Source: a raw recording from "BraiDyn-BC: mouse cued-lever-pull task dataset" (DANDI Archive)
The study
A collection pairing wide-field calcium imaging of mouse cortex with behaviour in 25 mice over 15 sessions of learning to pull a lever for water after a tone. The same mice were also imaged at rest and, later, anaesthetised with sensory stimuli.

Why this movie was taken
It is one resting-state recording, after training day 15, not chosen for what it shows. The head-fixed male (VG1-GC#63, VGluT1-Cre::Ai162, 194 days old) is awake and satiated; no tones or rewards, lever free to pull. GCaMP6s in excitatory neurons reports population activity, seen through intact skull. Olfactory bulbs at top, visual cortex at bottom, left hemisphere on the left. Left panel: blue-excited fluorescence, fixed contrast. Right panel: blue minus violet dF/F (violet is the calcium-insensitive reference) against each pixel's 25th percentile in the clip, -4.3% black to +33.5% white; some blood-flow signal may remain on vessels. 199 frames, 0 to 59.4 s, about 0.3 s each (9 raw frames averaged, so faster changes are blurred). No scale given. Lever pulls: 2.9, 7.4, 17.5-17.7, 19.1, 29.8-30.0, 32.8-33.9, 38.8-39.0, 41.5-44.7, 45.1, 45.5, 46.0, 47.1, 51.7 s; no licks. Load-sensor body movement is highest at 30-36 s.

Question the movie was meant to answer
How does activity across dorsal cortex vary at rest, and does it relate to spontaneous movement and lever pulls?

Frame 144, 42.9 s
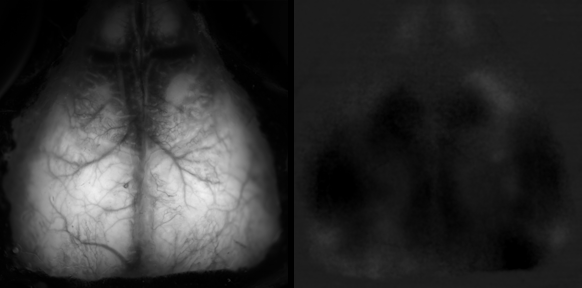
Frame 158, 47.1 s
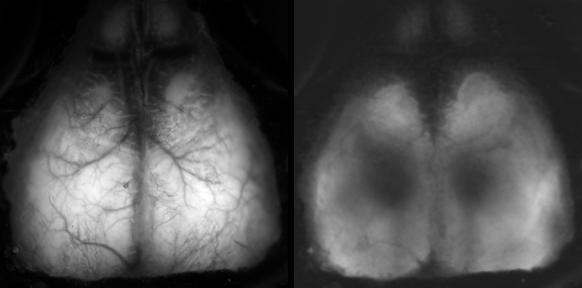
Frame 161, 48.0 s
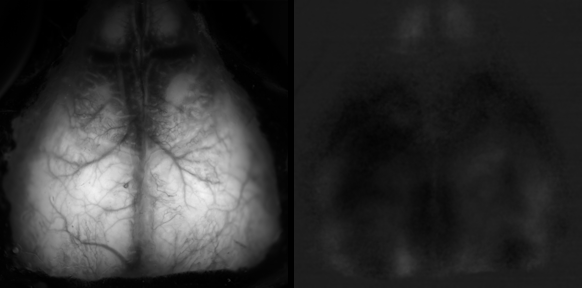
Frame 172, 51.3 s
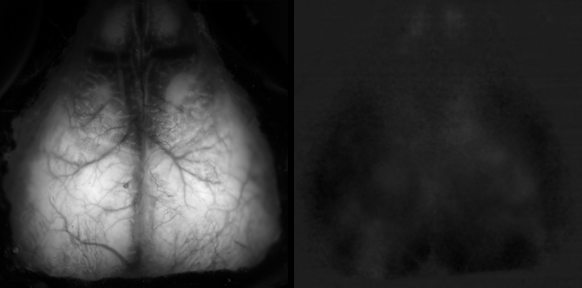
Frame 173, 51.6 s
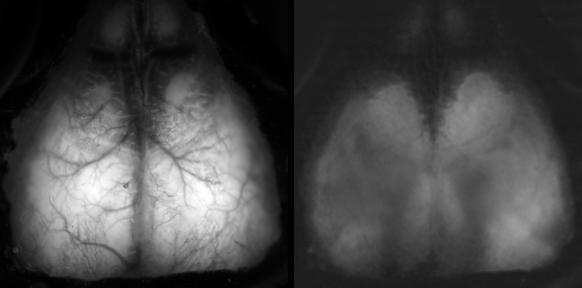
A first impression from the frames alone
A frontal island switches on during a held pull while cortex behind it is below baseline. Well after the 41.5 s pull onset, a right anterolateral patch is faintly present at 42.3-42.9 s, then both sides become intense at 44.1 s with a sharp posterior limit and dark cortex behind. No lick was recorded. It peaks shortly before the 44.7 s release, so it could reflect holding force, preparation for release, jaw or tongue movement without licking, or withheld action in a trained mouse. The front-active, back-suppressed split is unlike the pull-onset bursts. The function is a guess.

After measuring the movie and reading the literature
Frontal activity during a hold, probably not hold-specific
In one long lever hold by a resting mouse, the front-outer cortex on both sides lit up while much of the cortex behind it was low, but closely similar maps appeared around a pull onset in the same clip and in 13 bouts of another resting mouse that were all away from pulls, so holding or letting go is not needed to produce it; what triggers it was not tested.

What cannot be tested here comes first. This is one event in the only long hold of the clip, and there was no face video or paw tracking, so its trigger and mechanism are unknown.

What is seen is solid. In the last second of a 3.2 s lever hold, anterolateral frontal cortex on both sides rose, the right from about 2% to 21.5% and the left to 15.5%. Off-brain noise is 0.03%, and the rise is in the uncorrected blue fluorescence, so the processing did not create it. Half of the posterior pixels were below zero at the peak, against 17% in a typical frame. But posterior cortex was already low by about 42.6-42.9 s, after the burst that followed pull onset, and barely changed as the front came on. The front rose over an existing trough; the percentile zero and black clipping make that trough look deeper.

Is it about holding or release? Probably not. Three bouts in this clip share the map: the hold, one around the onset of another pull, and one after the release. The contrast with pull-onset bursts drawn by the first reader is therefore weaker than stated. In a second resting mouse, 13 of 13 bouts were more than 0.6 s from any pull, a result stable across thresholds. In the same mouse's task session, front activity fell to about zero before release in both holds that ended without licking.

Several results go the other way. In this mouse all 3 strict bouts lie near pulls (p 0.01, but few and clustered), and pull-free examples appear only with a looser match. One task hold with licking did rise before release, and another rose slightly. Strong repeats come from only 1 of 5 other movies; 2 more give weak ones and 2 give none, including the same mouse at task. The dark posterior accompanies only some of the second mouse's events: 16 of 40 frames have most posterior pixels below zero. I therefore claim only that hold and release are not needed for this pattern in these two resting mice, at about 0.7.

Silent jaw, tongue or paw movement is a plausible trigger: the same front is strong during licking (12.8% against 3.7%). But the lick map is wider, and gross body movement at these moments was below average.

None of the source-paper passages read describes this. The nearest paper opened, PMC8285666, shows anterolateral and tongue-jaw cortex active before licking, with jaw movement as a confound; recurring motifs and frontal states are also known. What is new is the setting alone, so interest is low.

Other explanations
(a) Holding force or release preparation, about 0.1. For: peak 0.3-0.6 s before release; all 3 strict bouts near pulls. Against: in 2 of 2 lick-free late holds of the same mouse's task session the front fell to about zero before release (to 15.4 s and to 54.1 s), and the hold ending at 33.9 s fell from 13.4 to 7.4%. Contrary: of the other 5 task holds, all with licking near release, one (18.2-19.4 s) rose by up to 5.1% per bin and one (29.9-32.4 s) by up to 2.1%, the remaining 3 fell or stayed flat. Rewarded holds may also differ from unrewarded ones.
(b) Silent jaw, tongue, face or paw movement, about 0.5, overlapping the main explanation and untested. For: position; front 12.8% during lick+hold against 3.7% in hold without licks; frame 148 displacement 0.118 px against clip median 0.048. Against: lick map only r 0.55 and includes limb cortex; the displacement is common; load-sensor movement at match frames is below the clip mean in both resting mice (0.41 against 0.65; 0.33 against 0.78, in coarse 2 s bins); the shape also occurs weakly under anaesthesia.
(c) Withheld action, about 0.04. Not tested.
(d) Motion, blood-flow or scaling artefact for the frontal signal, about 0.03: present in raw blue, unsaturated, little movement. Scaling does affect how dark the back looks.
(e) Active suppression of posterior cortex by the frontal event, about 0.05: it was low already and did not fall further.

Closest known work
Nearest: PMC8285666 (Esmaeili 2021, opened by passage). Same: wide-field calcium in head-fixed mice, with ALM and tongue-jaw cortex active before licking and delay activity localised to ALM in trials without jaw movement. Differs: cued whisker-lick task. What is left as new is only the setting: rest, an unrewarded hold, no detected lick.
PMC9671502 (opened by passage): wide-field activity before self-initiated lever pulls with many other movements; about pull onset, not hold or release.
PMC5328594 (opened by passage): spontaneous cortical motifs in awake and anaesthetised mice; spike-triggered, no lever.
PMC10312965 (opened by passage): seven recurring cortical states including frontal activation >1 s; freely moving maze.
PMC12871110 (opened by passage): resting motifs and spontaneous paw movement; mutant comparison.
PMC10255067 (search abstract only): ALM face/mouth field neurons in spontaneous licking and forelimb movement.

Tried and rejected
Artefact checks (raw blue, registration, saturation, off-brain noise): the frontal signal survives. Could the processing have made it? Not the frontal rise, which is in raw blue. But averaging 9 raw frames limits timing to 0.3 s and could hide order within a bin; the 25th-percentile zero and black clip exaggerate the dark back; r removes each frame's spatial mean, so it compares shape, not level; a 60 s excerpt of a 10 min recording makes the near-pull counts small. Front-back anticorrelation is not a rule: +0.51 here, -0.35 in GC#51, +0.80 anaesthetised. Spatial controls are imperfect outside GC#51: one frame (flipped) and two frames (shifted) in GC#48 and one (shifted) in GC#124 pass 0.75 by chance, so weak matches there mean little. One of 2 anaesthetised bouts coincides with white noise (24.3 s). Other mice were aligned by translation only.

